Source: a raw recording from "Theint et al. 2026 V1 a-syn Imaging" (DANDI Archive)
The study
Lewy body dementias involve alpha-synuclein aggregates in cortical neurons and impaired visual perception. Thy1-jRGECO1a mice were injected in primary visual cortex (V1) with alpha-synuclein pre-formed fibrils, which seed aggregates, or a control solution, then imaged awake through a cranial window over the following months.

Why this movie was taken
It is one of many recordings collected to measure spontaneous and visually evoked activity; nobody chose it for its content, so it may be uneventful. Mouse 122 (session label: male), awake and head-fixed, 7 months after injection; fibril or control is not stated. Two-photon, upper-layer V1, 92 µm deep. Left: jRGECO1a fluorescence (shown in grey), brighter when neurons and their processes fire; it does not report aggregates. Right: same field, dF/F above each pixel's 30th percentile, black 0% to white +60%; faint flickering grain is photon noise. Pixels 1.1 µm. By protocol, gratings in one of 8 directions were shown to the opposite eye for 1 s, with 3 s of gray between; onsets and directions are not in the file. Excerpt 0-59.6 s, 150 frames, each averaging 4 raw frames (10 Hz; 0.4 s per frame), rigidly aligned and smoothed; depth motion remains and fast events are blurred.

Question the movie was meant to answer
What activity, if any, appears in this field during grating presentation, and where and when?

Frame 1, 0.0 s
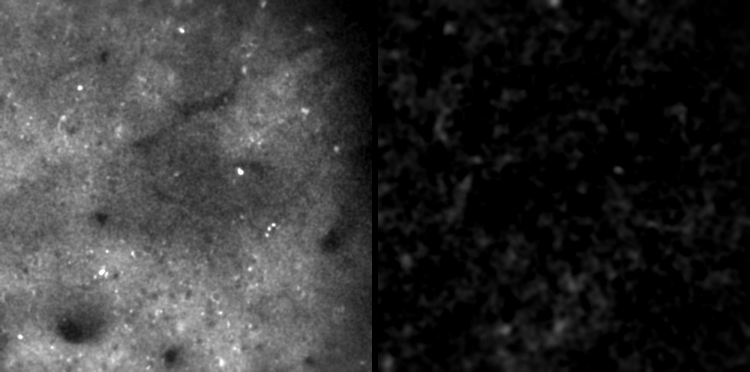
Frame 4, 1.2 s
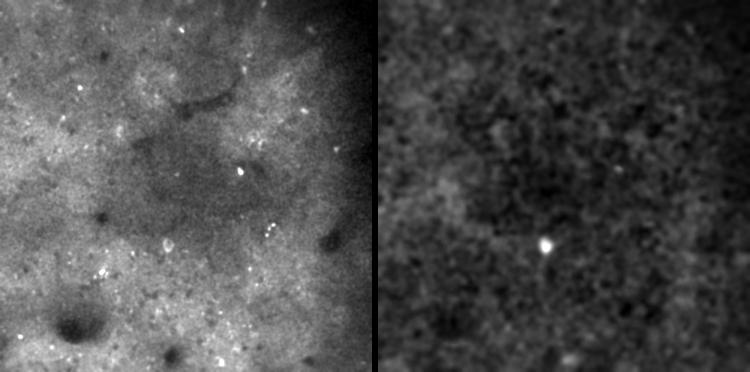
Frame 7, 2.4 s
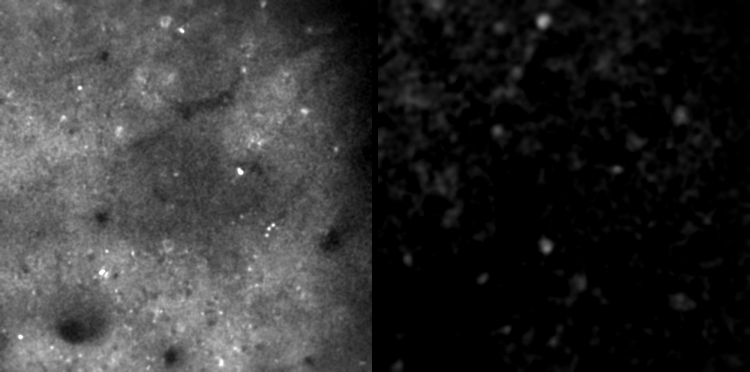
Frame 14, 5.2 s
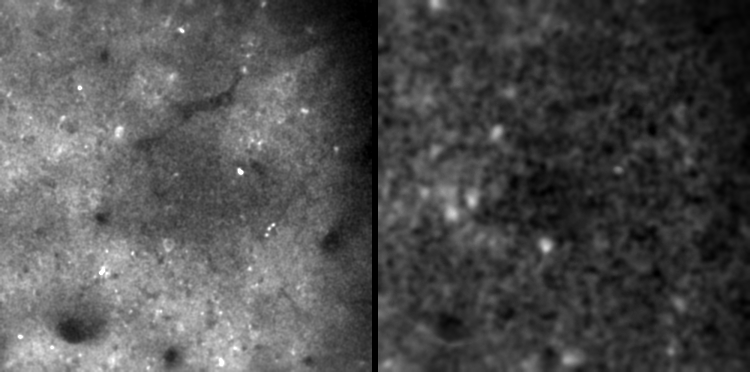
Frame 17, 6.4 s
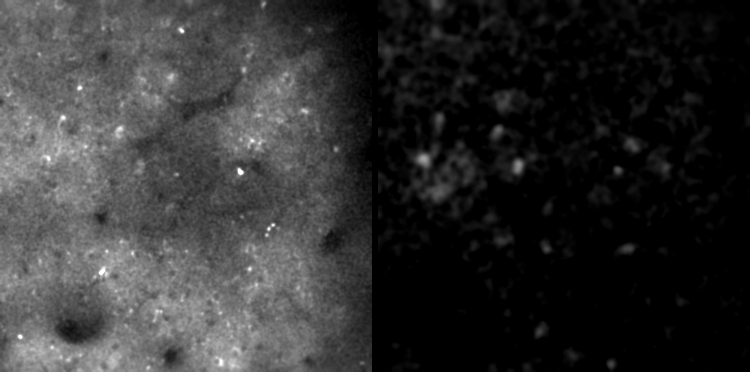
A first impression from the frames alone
Neuropil may have two rises and two troughs per 4 s cycle. Seen: besides the rise with the rhythmic soma, many rises called off-rhythm fall about 1.6-2.4 s after its onset (7.2-7.6, 15.2, 18.4, 39.6, 54.8, 59.2 s). Troughs also cluster, either about 0.8-1.6 s after onset (6.8, 10.8, 30.4, 42.4, 46.8, 54.0, 58.4 s) or just before the next onset (20.8, 36.8, 44.4, 48.8, 56.0 s). Inference: this suggests a response, a fall, then a rebound or grating-offset response, rather than unrelated spontaneous input. Inhibition followed by recovery, ON and OFF input, or arousal could produce it. The second rise is not present in every cycle and these times were picked by eye.

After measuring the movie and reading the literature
Neuropil rises once per cycle; second rise unproven
In this mouse's visual cortex the diffuse background signal brightened in 13 of 15 four-second stimulus cycles and usually fell straight afterwards, but a suspected second brightening did not exceed random fluctuation, although a small or occasional one cannot be excluded.

When a grating appears, the dense mesh of axons and dendrites in visual cortex tends to brighten together. The reader suggested that here it does so twice per 4 s cycle, with two falls between. The decisive tests, stimulus times, a longer grating, and running or pupil traces, cannot be run on this file. I could only fold the masked neuropil on the 4 s period, and the fold does not show a second rise.

What holds. The signal rises in 13 of 15 cycles and falls from its peak in 12 of 15. The mean goes from about -1% to +5.6% and then to -5.2%. The rhythmic cell peaks at the same phase in 14 of 15 cycles, so the fall comes 0.8-1.6 s after the response, as the reader saw. Locking is specific to 4.0 s. The same mouse 8 um deeper does this in 13 and 14 of 14 cycles, while black-screen movies rise in 8 and 7 of 14. Two other grating mice lock weakly with other shapes. The claim therefore covers one mouse. In the main movie the dip is not significantly below the pre-rise level (9 of 15 cycles, p=0.14); in the deeper one it is (12 of 14, p=0.005).

What is not supported. Most listed bumps and early troughs are real fluctuations, but their counts match one rise, one dip and unlocked fluctuation: 8 late peaks against 8.2 expected, 11 early troughs against 9.7. The late phase exceeds the next early phase in 8 of 14 cycles, by 1.01 +/- 0.98%, p=0.29; in the deeper movie 5 of 13, p=0.49. Power at 0.5 Hz is present, but a single rise and dip gives most of it. This rules against a second rise as large as the first in every cycle (90% power). It does not exclude a small one, or one in some cycles (19-47% power).

What the dip is remains untested. Suppression after the response is my inference. Blood-volume dimming is a serious partial rival: gratings lower GFP in mouse V1, and static bright points here fall slightly at the same phase. Motion is unlikely; a little screen light in the rise is unresolved. Four-frame averaging could hide an offset response but not create the locking.

Grating-evoked, field-wide neuropil is known (PMC5519560), and late reactivation after flashes has been reported (PMC4537103) but is not shown here. What is left is a post-response dip in one jRGECO1a mouse. The source paper could not be read, and injection type is unstated, so nothing follows about alpha-synuclein.

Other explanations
1. Second rise by rebound or grating offset, small or in some cycles only (about 15%). For: +1.01 +/- 0.98%; single late values reach +7 and +8%; low power. Against: 8/14 cycles, corrected p=0.29; 0.06%, p=0.49, 5/13 cycles at 100 um; deeper dips are followed by smaller, not larger, recoveries (r=+0.38 and +0.16 between values). A full-size second rise in every cycle is unlikely (90% power).
2. OFF response merged into the first rise or hidden by the fall: cannot tell at 0.4 s without onset times.
3. Hemodynamic dimming as the dip (about 30%, at least in part). For: static puncta fall at 2.0 s by 1.9 +/- 0.9% and 2.7 +/- 1.3%; vessel core/ring -1.6 +/- 0.7%; at 100 um the dip is strong where the rise is weak (a check maps); gratings lower GFP in mouse V1. Against: dips to -15% seem too large and quick (inference).
4. Screen light in the rise (under 10% as main cause). For: vessel pixels imply up to 8.8 raw units additive against 25 in nearby neuropil. Against: darkest 1% of pixels implies at most 1.7. The estimates disagree; unresolved.
5. Arousal or running: not recorded; may supply the unlocked variance (inference).
6. Motion or focus: r with shift -0.07, with structure 0.00; unlikely.

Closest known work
Nearest: PMC5519560 (passages opened): two-photon neuropil in mouse V1 layer 2/3 responds strongly, reliably and coherently to moving gratings. Same: field-wide grating-related neuropil rise. Differs: OGB/GCaMP6s; no post-response dip or second rise in the passages read. Left as new: only the dip in one jRGECO1a mouse, cause untested.
PMC4537103 (passages opened): a 0.05 s grating flash in awake mouse V1 evokes early activation and a late reactivation lasting up to about 2 s. Same: the two-response form proposed. Differs: brief flashes, single cells; not shown here.
PMC11002944 (passages opened): Thy1-GCaMP6s visual cortex; calcium falls below baseline after microstimulation, and a visual train gives onset and offset activation. Differs: 10 s trains, widefield.
PMC12119086 (passages opened): gratings lower two-photon GFP by hemodynamic occlusion. Same: rival for the dip. Differs: activity-independent green label.
PMC8643497, PMC6181368 (not opened; abstract openings only): alpha-synuclein cortical imaging; the Thy1-jRGECO1a line.

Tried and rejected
My first null and first power test removed the mean cycle before phase randomisation, which left no noise at the cycle harmonics. It gave a misleading p=0.005 for the late mean in a check and overstated power. A check refills those harmonics and gives p=0.29; the counts hardly change. The corrected null is also approximate.
0.5 Hz power as proof of two rises: one rise and one dip give 3.06 of 3.45% (main) and 4.34 against 4.16% (100 um).
Rebound scaling with dip depth: wrong sign. Repeating direction order: inconsistent. Motion and focus: flat. Light pickup for timing: estimates disagree.
Processing: averaging 4 raw frames blurs events under 0.4 s and could merge or hide an offset response, but cannot itself make 4 s locking; the black-screen movies were processed the same way and lack it. No repeated frames. The right panel clips below baseline (63% of its pixels are black at the trough), so the left panel was used. A 60 s excerpt gives only 15 cycles.

